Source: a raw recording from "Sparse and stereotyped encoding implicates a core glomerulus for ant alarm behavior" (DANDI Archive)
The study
The authors image odour-evoked calcium signals in the antennal lobe, the first smell centre of the brain, of living clonal raider ants (Ooceraea biroi). They ask how alarm pheromones are represented across its glomeruli, and how alike this is between individuals, using alarm pheromones, general odorants and a paraffin oil control.

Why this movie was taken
It is one of many recordings, each of one odour in one ant; nobody chose it for what it shows. A worker 91-98 days into adulthood (ie1-DsRed, ObirOrco-QF2, 15xQUAS-GCaMP6s) was given 3% 4-methyl-3-heptanol, an alarm pheromone, from 2.3 to 7.3 s. GCaMP6s in olfactory sensory neuron axons brightens as calcium rises. Two-photon imaging of the right lobe; up is lateral, right anterior, but the picture may be rotated or mirrored. Left: fluorescence, dim planes brightened. Right: dF/F rise over the first two volumes, black 0% or less, white +150%; falls are not shown, and movement or depth drift can cause speckle, patches or bright edges. Both are maximum projections of 8 of 33 planes (35-140 µm deep), so depth is lost. Sideways shifts were corrected per plane; bleaching was not. 40 volumes, about 1.2 s apart, 0-47.18 s; 0.385 µm per pixel.

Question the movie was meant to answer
Does fluorescence in the antennal lobe change around the odour pulse, and if so where, when and for how long?

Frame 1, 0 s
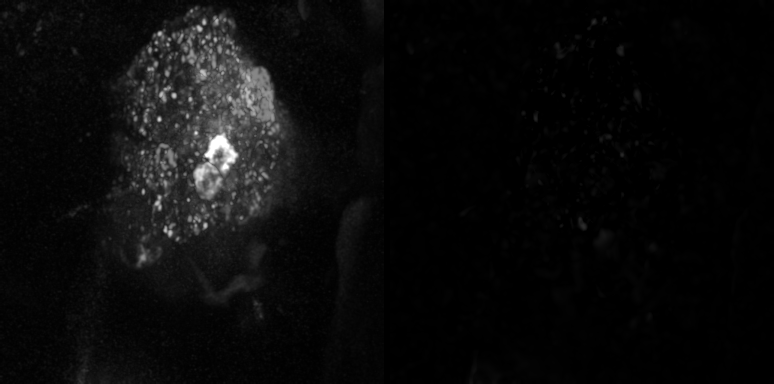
The antennal lobe is at rest, about two seconds before the pheromone arrives. Olfactory sensory neurons in the antenna send axons here. In insects generally, neurons with the same odorant receptor converge on one glomerulus, where they synapse onto projection neurons and local interneurons; clonal raider ants have roughly 500 glomeruli. GCaMP6s is in the axons of neurons expressing Orco, the shared co-receptor, so a rise would report calcium entering these axons and their terminals as spikes arrive, the input to the lobe rather than its output. The odour tests whether an alarm signal recruits many glomeruli or a dedicated few.

Two adjoining glomeruli near the middle of the lobe are already much brighter than their neighbours, with label concentrated around their rims. That could mean dense axon terminals, strong expression or high resting calcium; one image cannot separate these, and it does not make them pheromone-responsive. The many small bright grains across the lobe may be axonal swellings or autofluorescent granules in this old worker. The dF/F map is nearly empty, as it must be because this volume helps define baseline, so its faint specks are not evidence of activity.

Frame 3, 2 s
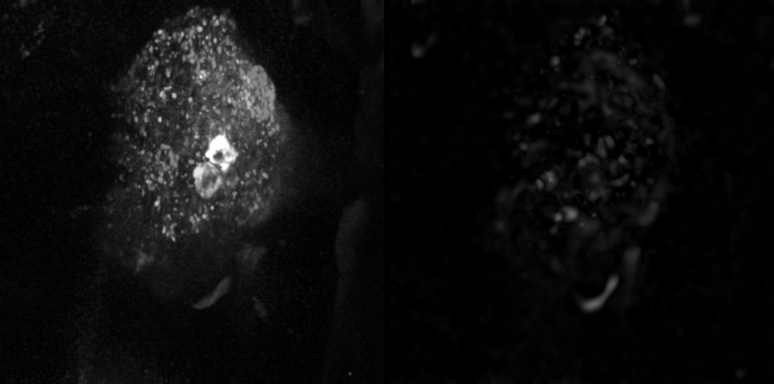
The brain has shifted inside the head just as the pheromone pulse begins, and no glomerulus yet shows a convincing calcium response. This volume starts at about 2.4 s, barely after odour onset, and the pheromone must still reach the antenna and drive spikes into the lobe. The forked structure just outside the lobe, possibly a trachea or nerve, now appears as a crescent, while many grains change shape or fade and the brighter of the two central glomeruli shows a smaller, sharper core. Such changes fit tissue moving in depth, perhaps through muscle contraction or gut or haemolymph movement; whether the air or odour provoked it cannot be told.

The dF/F map therefore fills with weak speckle across the lobe, strongest in that crescent outside it. Input calcium would more likely fill a whole glomerulus. An early weak response could be hidden here, so the test is whether a glomerulus-sized rise persists in the next volumes.

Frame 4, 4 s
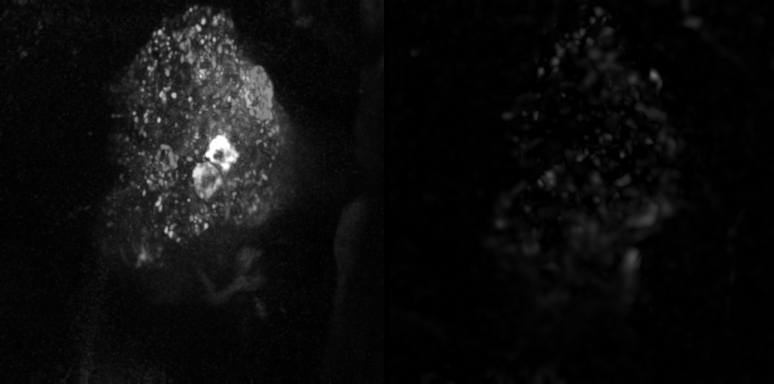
The antennal lobe is settling back toward its earlier position, and the pheromone, now well into its pulse, has still not produced a strong calcium rise in any glomerulus. The forked structure outside the lobe has regained its branched outline and most of its crescent has left the dF/F map, which supports a brief shift of the tissue. The two bright central glomeruli show no coherent rise, so their brightness still looks like a resting property.

One weak rise does persist: a patch at the lobe's margin, on the side nearest the forked structure, has broadened to about glomerular size, with faint diffuse signal spreading beside it. Sensory axons there may be starting to admit calcium, but one arm of the forked structure, just outside, also remains raised, so incomplete return in depth explains both equally well. A true response should strengthen while the odour lasts and decay afterward; a lasting displacement would stay flat.

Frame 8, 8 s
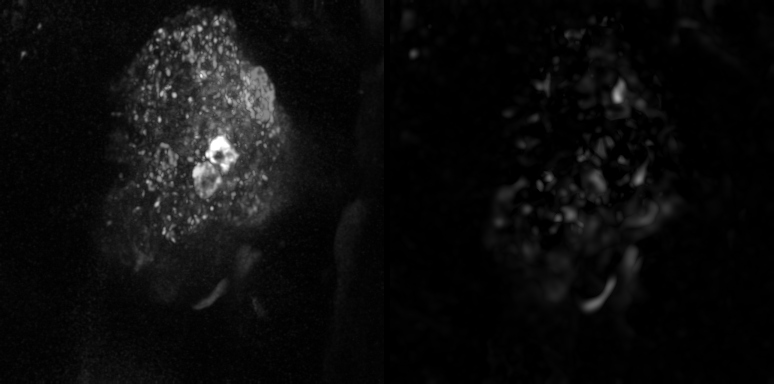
Sensory axons at a few small sites in the antennal lobe have probably begun responding, several seconds after the pheromone was switched on. The first rise appears at about 5 s beside the large, evenly labelled compartment, as a core about 6 µm across with a dimmer neighbouring part. It jumps from about 10% to nearly 60% while the rest of the lobe keeps its position, which favours calcium entry over displacement, and the core persists just past odour offset. A second recording of the same odour in this ant shows no such rise there, so its link to the pheromone is uncertain.

Three weaker sites have better support, because they recur there at the same places and nearly the same times. A small branched patch among the granules, across the lobe from the large compartment, appears at 6 s and peaks near 30% at 7 s. A compact spot between the central glomeruli and the lobe margin starts to rise at 7 s, and a patch on one side of the dimmer central glomerulus by 8 s. The delay probably reflects slow arrival of the odour at the antenna.

By 8 s the brain has also shifted again: the forked structure becomes a crescent and speckle spreads. The margin patch near that structure fades and returns with it, so it still looks like movement. So far the input looks sparse.

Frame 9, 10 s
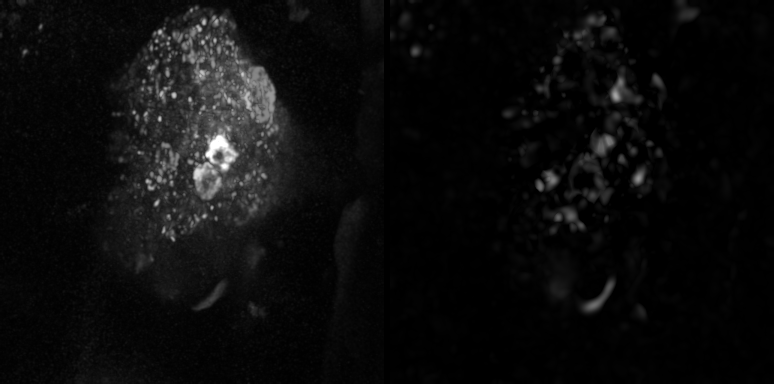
Sensory axons probably stay active at the compact spot between the central glomeruli and the lobe margin, about 2.5 s after the odour ended, although the brain remains displaced. The spot holds near 50% through two volumes, and the small branched patch across the lobe is fading slowly, as calcium would after a brief response.

Tissue movement explains much of the rest. The forked structure is still a crescent, and the diffuse rise across the lower lobe has faded. The dimmer central glomerulus shows a thin dF/F ring around an empty middle, its patch weakened for now, and the large compartment brightens along its outer edge, as structures with sharp borders would if they changed depth. New patches beside the brighter central glomerulus and in the granular region on the far side of the dimmer one also arise in this displaced state, so they are weak evidence of recruitment.

The candidate site beside the large compartment has kept its brightness and only changed outline. Prolonged axonal firing or lingering odour could sustain it.

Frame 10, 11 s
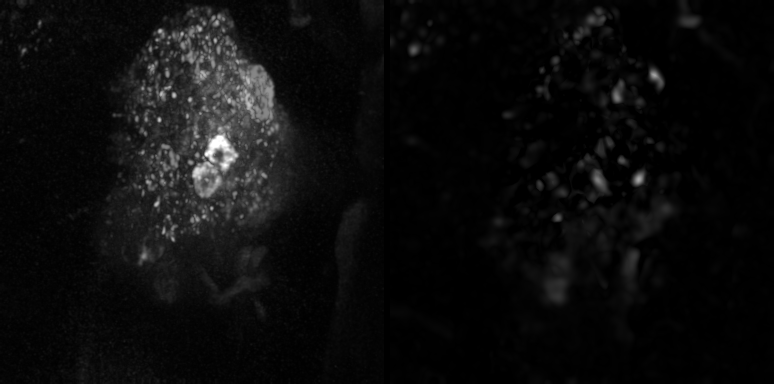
Calcium probably keeps rising in sensory axons at two sites, about four seconds after the odour ended, while the antennal lobe returns toward its earlier position. The compact spot between the central glomeruli and the margin reaches about 60%, and the patch on one side of the dimmer central glomerulus re-forms at about 50%. Both strengthen as displacement artefacts leave, which back-and-forth movement alone would not predict. Odour lingering at the antenna, or prolonged firing of the axons, could keep calcium high after the pulse.

Other signals go with the shift. The forked structure regains its branches as its crescent leaves the dF/F map, and the patches beside the brighter central glomerulus and among the granules shrink or fade. The diffuse lower-lobe signal returns with the branched outline, so it too probably follows position.

The candidate site beside the large compartment dims by about a third but does not vanish, so part of its strength depends on position. The small branched patch across the lobe continues to fade. The new streak along the large compartment's outer edge lies at a sharp border, where residual displacement is likelier than calcium entry.

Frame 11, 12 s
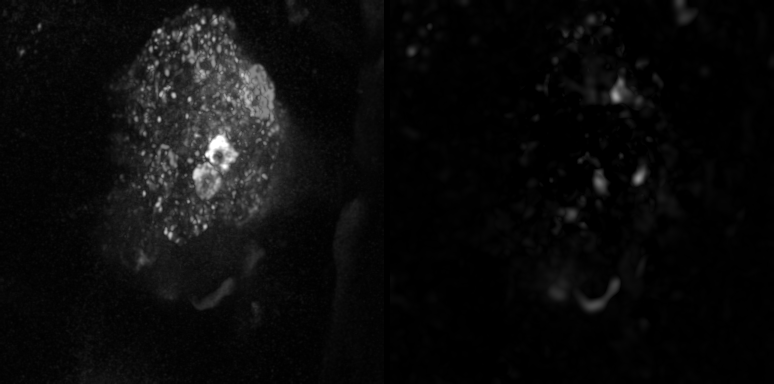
Calcium probably remains raised in axons at two sites, about 5 s after the odour ended, despite another shift of the brain. The compact spot between the central glomeruli and the margin and the patch on the dimmer central glomerulus stay near 50% in this displaced volume, almost as in the settled one before. They stand out because most other speckle has faded. Simple back-and-forth movement does not explain that. The small branched patch across the lobe is nearly gone, giving the briefest rise and fall so far.

The forked structure is once more a crescent, and the diffuse lower-lobe signal fades as it did at 10 s, so both follow tissue position. The candidate site beside the large compartment has brightened and widened with the shift. The haze beside it ends in a straight edge that no glomerulus or axon bundle would make, probably from movement during scanning, so its breadth here is unreliable.

The patch covers only part of the dimmer glomerulus. It could be a neighbouring glomerulus at another depth seen in projection, or active terminals in one sector.

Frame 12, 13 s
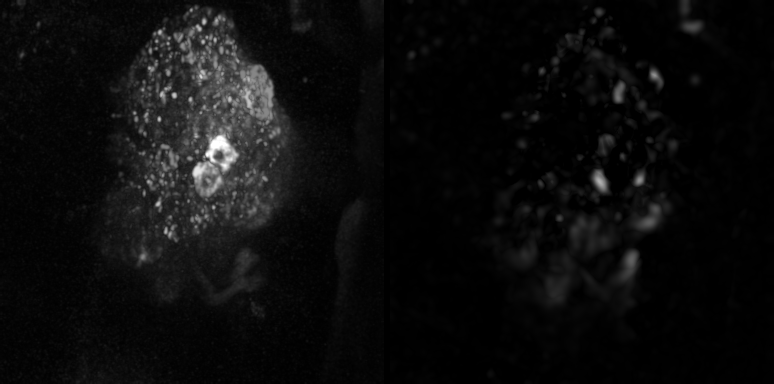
Calcium probably climbs further in axons on one side of the dimmer central glomerulus, about six seconds after the odour ended, as the lobe swings back toward its earlier position. That patch reaches about 85%. The compact spot between the central glomeruli and the margin stays near 60%, while the small branched patch across the lobe has almost returned to baseline after roughly six seconds. Different sets of sensory axons therefore appear to follow different time courses: one brief, two prolonged.

The two prolonged sites keep their places in both tissue positions, and both also light up after the same odour in a second recording from this ant. A slow drift that happened to repeat could mimic this, so calcium entry is probable rather than certain.

The forked structure regains its branches and its crescent leaves the dF/F map. The diffuse lower-lobe signal and the margin patch nearest that structure return with it, so tissue position probably explains both. The candidate site beside the large compartment contracts to a small core and loses its straight edge, so much of its breadth came from movement; the core itself may be axonal calcium.

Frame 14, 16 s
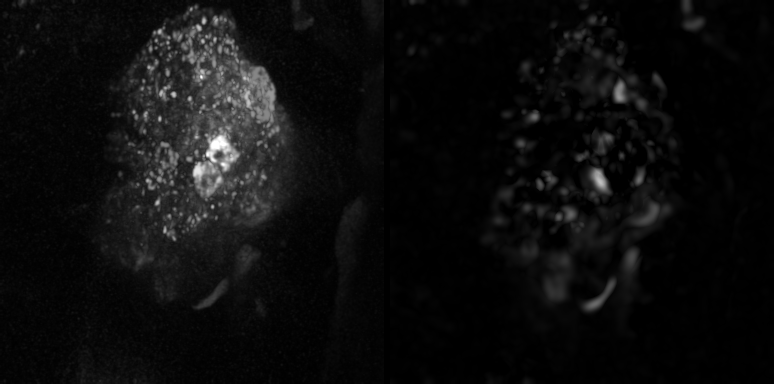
The response on one side of the dimmer central glomerulus reaches a plateau of about 90 to 95%, roughly 7 to 9 s after the odour ended, while the compact spot nearer the margin begins to decline from about 50 to 40%. The patch holds through a settled volume and then a shifted one, so it is not simply following tissue position. GCaMP6s itself loses calcium within about a second (signal decay rates of 1–5 per second at 20 °C, PMC5138832), so rises this long probably need continuing calcium in the axons, from lingering odour or prolonged firing. Slow drift across a densely labelled rim remains the main alternative for the patch.

The brain holds near its earlier position for about a second, then shifts by 16 s. The forked structure is a crescent once more and speckle spreads through the granular region, as in earlier displacements.

The candidate site beside the large compartment holds its size while settled, then brightens and widens slightly when displaced, so movement still contributes there.

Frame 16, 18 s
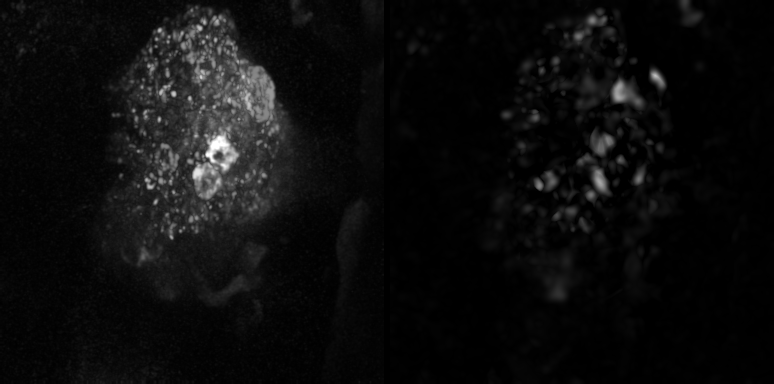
The strongest probable response is past its peak: the patch on the dimmer central glomerulus dims slightly to about 80%, 10 to 11 s after the odour ended. The compact spot between the central glomeruli and the margin holds near 40%. Both outlast the pulse, and they change slowly while the brain moves again.

The forked structure stays a crescent through 17 s, then regains its branches by 18 s, yet the lobe does not return to its earlier settled pattern. The lower-lobe signal keeps fading, and the margin patch nearest that structure, much weaker by 17 s, does not recover. A two-position picture is therefore too simple: the tissue probably also drifts, deforms or moves partway through a volume.

The candidate site beside the large compartment strengthens to about 80% and stays broad, while that compartment's outer edge brightens and its texture sharpens, as if it now lies at a different depth. Late axonal activity could contribute, but the change in its neighbour makes depth the safer reading. A patch beside the brighter central glomerulus also strengthens; it has come and gone with movement, so it is poor evidence of input.

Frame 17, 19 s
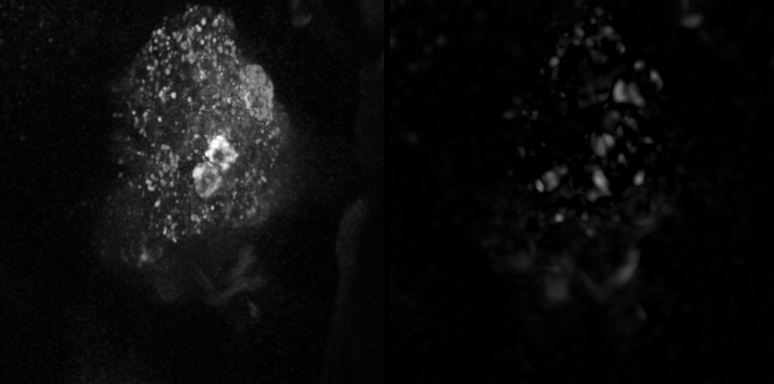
Calcium probably continues to fall slowly in axons on the dimmer central glomerulus, where the patch is down to about 65%, 12 s after the odour ended. The compact spot nearer the margin stays near 40%. No new site joins them.

The antennal lobe comes closer to its earlier settled position. The forked structure opens its branches fully, one arm returns to the dF/F map along with diffuse lower-lobe signal, and much of the fine speckle among the granules clears. At 18 s the tissue had therefore probably not finished returning. The two probable responses do not clear with that speckle, which separates them from the movement pattern.

The candidate site beside the large compartment drops from about 75 to 45% but stays broad, now with two parts divided by a darker seam. Its size no longer follows the back-and-forth shift as closely as before, so slow deformation, sustained local activity, or both may shape it.

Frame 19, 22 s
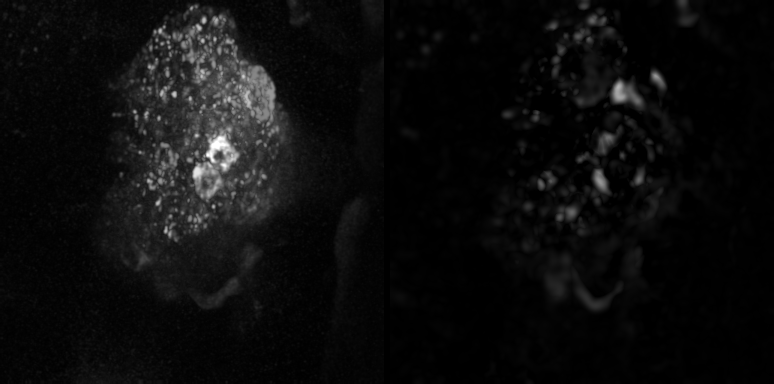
The two probable odour responses persist with little net change about 14 s after the odour ended. The compact spot stays near 40%, and the patch on the dimmer central glomerulus varies between about 55 and 70% as the brain completes another swing. Movement therefore modulates the patch more than the spot. Calcium lasting this long points to continuing input or slow clearance in those axons rather than to the sensor alone.

At 21 s the forked structure is still branched, with one arm strongly raised, and the lobe-margin patch nearest it reappears. By 22 s it is a crescent, the arm and patch have faded, and speckle spreads through the lower granular region. The patch's return shows that its absence at 17–19 s was not permanent, which again ties it to tissue position.

A faint, rounded rise in the upper lobe, beside the candidate site, strengthens at 21 s and broadens by 22 s. It fills an area about the size of a large glomerulus, as axonal calcium would, but its spread during the shift and its rim of displaced granules favour a change of depth. The candidate site stays broad and two-part, and brightens during the swing.

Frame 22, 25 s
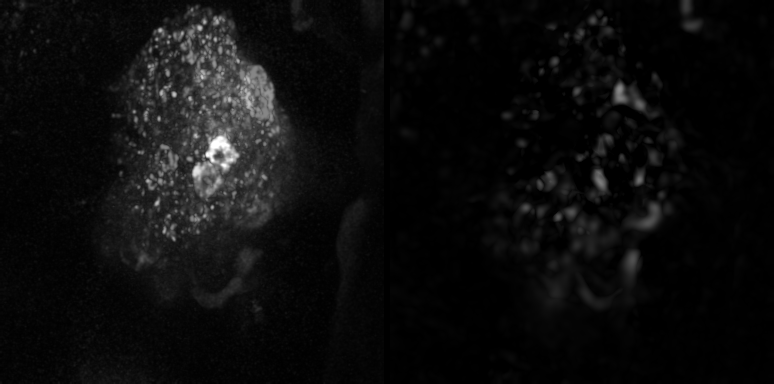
Axons at the compact spot between the central glomeruli and the margin still appear to hold raised calcium, near 40%, about 15 to 18 s after the odour ended. The patch on the dimmer central glomerulus has fallen to between about 35 and 60%, lower than at its peak but varying with two more swings of the brain. No new site begins a response.

The forked structure opens its branches at 23 s and closes to a crescent by 24 s. The rounded upper-lobe rise vanishes within one volume as the branches open, supporting a change of depth.

The lobe-margin patch nearest the forked structure returns at 23 s and thins at 24 s. At 25 s it strengthens into a hook while the crescent remains, so my link between this patch and the branched outline was too strict. Late spontaneous calcium in axons there is possible, but the hook follows only part of a border, and a forked-structure arm and diffuse lower-lobe signal rise with it, so an intermediate tissue position is likelier.

The candidate site dims slightly but stays two-part.

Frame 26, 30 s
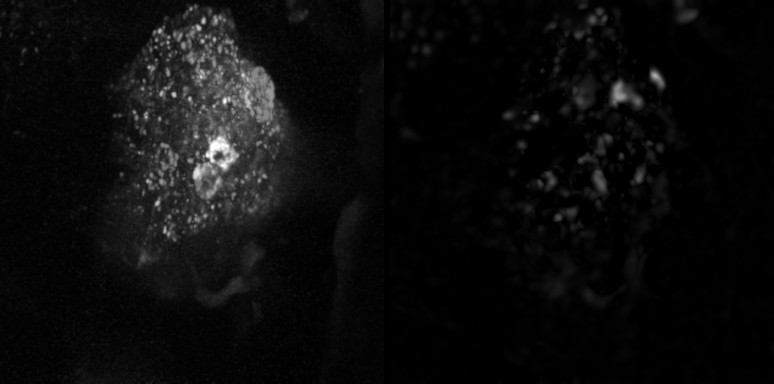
The compact spot's prolonged calcium rise drops by about half at 28 s, some 20 s after the odour ended, and stays low at about 20 to 30% through 30 s. The spot also stretches toward a nearby streak, so a change of depth may have hastened a slow decline. The patch on the dimmer central glomerulus rises once with movement at 28 s, then sits near 40%, less than half its peak. Both remain consistent with a response that is slowly clearing.

The brain keeps swinging. The margin hook blurs at 27 s, then returns strongly at 29 s with one forked-structure arm and diffuse lower-lobe signal as the branches open. All three largely vanish at 30 s, so joint movement of the tissue remains likelier than many axons clearing calcium together.

The rounded upper-lobe rise re-forms at 27–28 s, is broadest at 29 s and shrinks by 30 s. It spans both positions, so my tie to the shift was too simple; spontaneous axonal calcium is possible, although slow depth drift could also do this. A narrow patch on the large compartment's outer edge strengthens from 28 to 30 s, probably as its border drifts. The candidate site stays two-part and brightens at 30 s.

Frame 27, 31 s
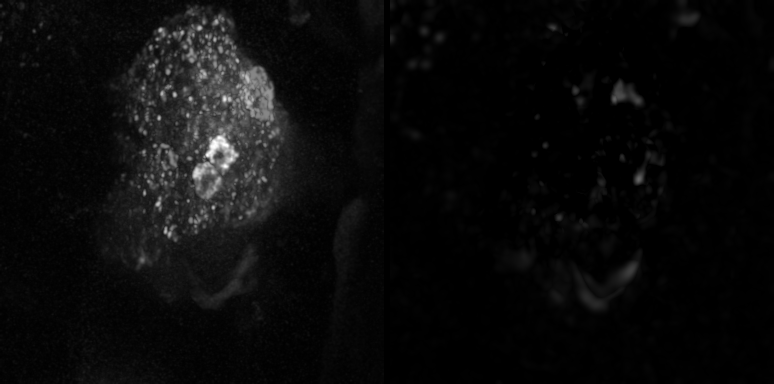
The brain moves again about 24 s after the odour ended, and much of the apparent signal in the antennal lobe disappears within one volume. The rounded upper-lobe rise shrinks to a few grains, the narrow patch on the large compartment's outer edge vanishes, and the patch on the dimmer central glomerulus fades to about 13%. Meanwhile the forked structure outside the lobe brightens as a broad crescent. Loss at several sites with opposite gain outside the lobe fits a change of depth better than many sensory axons clearing calcium together, so the patch's sudden loss need not mark the end of its response.

The compact spot between the central glomeruli and the margin survives, at about 35%, when nearly everything around it has gone. That is hard to explain by movement and supports real, slowly clearing calcium in axons there.

The crescent no longer goes with widespread speckle, so it does not mark a single tissue position. The candidate site beside the large compartment halves but keeps its two parts, so it too is more than a moving edge, though its cause remains open.

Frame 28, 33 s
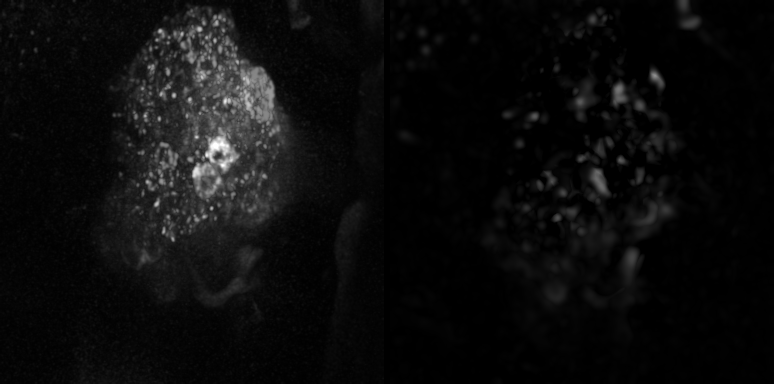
The brain swings back about 25 s after the odour ended, and many of the signals lost at 31 s return together within one volume. The forked structure reopens its branches as its broad crescent leaves the dF/F map. The margin hook, diffuse lower-lobe signal, a faint upper-lobe rise and the patch on the large compartment's outer edge all reappear. Bursts in many sensory axons could raise calcium this fast, but their joint loss and return, alongside an opposite change outside the lobe, make a change of depth much likelier.

The patch on the dimmer central glomerulus also returns, to about 50%. That is roughly half its peak near 16 s, so beneath the movement its calcium has probably been falling slowly. The compact spot nearer the margin dims to about 20%, a third of its peak, and is likewise clearing.

The large compartment loses its sharp internal mosaic, as if sampled at another level. The candidate site beside it keeps one bright part while its other half shrinks to a spot, so its outline still depends on position.

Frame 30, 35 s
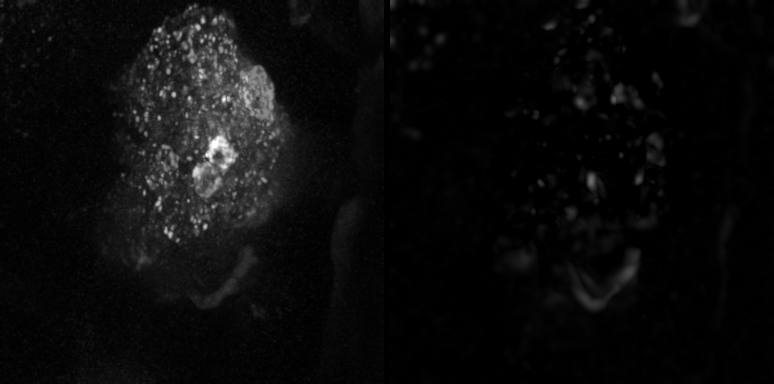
The compact spot, raised since the end of the pulse, is at about 25% nearly 28 s after the odour ended. The patch on the dimmer central glomerulus splits, then narrows and weakens as the brain shifts again by 35 s. Both remain visible while much of the granule speckle has cleared at 34 s, as residual axonal calcium would, but the patch's shape now changes with its rim, so movement contributes.

The forked structure closes to a crescent at 35 s, while the margin hook and much of the diffuse lower-lobe signal fade and the large compartment regains its internal mosaic, again pointing to a change of depth. The speckle cleared before the branches closed, so even the branched outline covers more than one tissue position.

A new rise about the size of a glomerulus appears on the lobe margin below the large compartment at 34 s and becomes clearer at 35 s, spanning the shift. Late spontaneous calcium in its axons is possible, but its uneven, dark-seamed outline suits a drifting border better. The candidate site becomes two-part again, now at only about 25%, so it too has declined.

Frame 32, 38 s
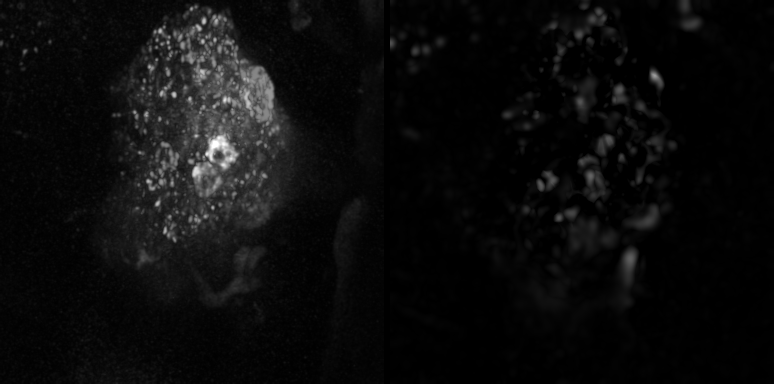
The compact spot between the central glomeruli and the margin has faded to about 15% by 29 to 31 s after the odour ended, so the axons there have nearly cleared their calcium. No new site begins a response.

The brain swings back toward its branched position. The margin hook and diffuse lower-lobe signal strengthen at 36 s, while the forked structure is still a crescent. By 38 s its branches have opened and the crescent has left the dF/F map except for one arm. This order suggests that the tissue passes through intermediate depths or deforms, with the lobe margin changing before the structure outside it.

The rise below the large compartment breaks into thin strands by 38 s, supporting a drifting border over calcium filling one glomerulus. Patches at both central glomeruli and a granular-region cluster grow, but they are now striped or ring-like, as shifting dense label would be. This differs from the smooth, solid patch on the dimmer glomerulus soon after the odour. The candidate site shrinks to mainly one part.

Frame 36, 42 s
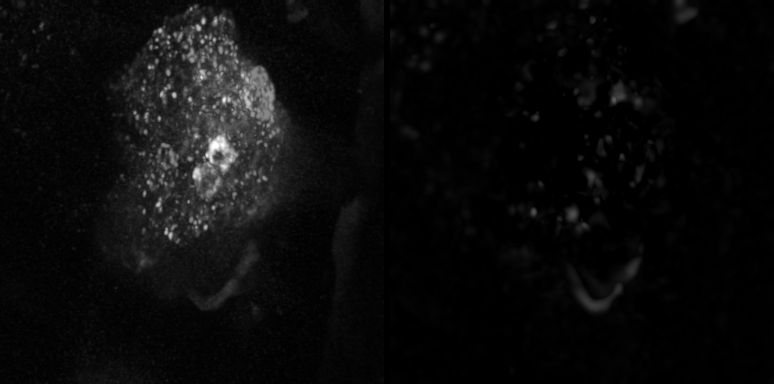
The compact spot between the central glomeruli and the margin is close to baseline, at about 10%, 31 to 35 s after the odour ended. Its axons have therefore probably completed a slow rise and fall. No new response begins.

The brain shifts almost every second. The margin hook smears at 39 s, re-forms at 40 s, fades at 41 s and is gone by 42 s, and the arm and lower-lobe signal fade with it, so repeated body movement, perhaps muscle contraction or haemolymph pumping, is likelier than axons clearing and refilling with calcium. At 40 s the hook coexists with the forked structure's crescent, so they are not strict alternatives.

By 42 s the lobe repeats the loss seen at 31 s: the granular cluster and outer-edge patch nearly vanish and the central patches shrink, while the crescent stays raised outside. This recurrence strengthens the case for a change of depth. The upper-lobe rise flares at 39 s, then thins. The candidate site broadens at 41 s and dims at 42 s. One small spot in the lower granular region stays bright at 42 s; it is a different site from the one that rose at the end of the pulse, and late spontaneous calcium is possible there.

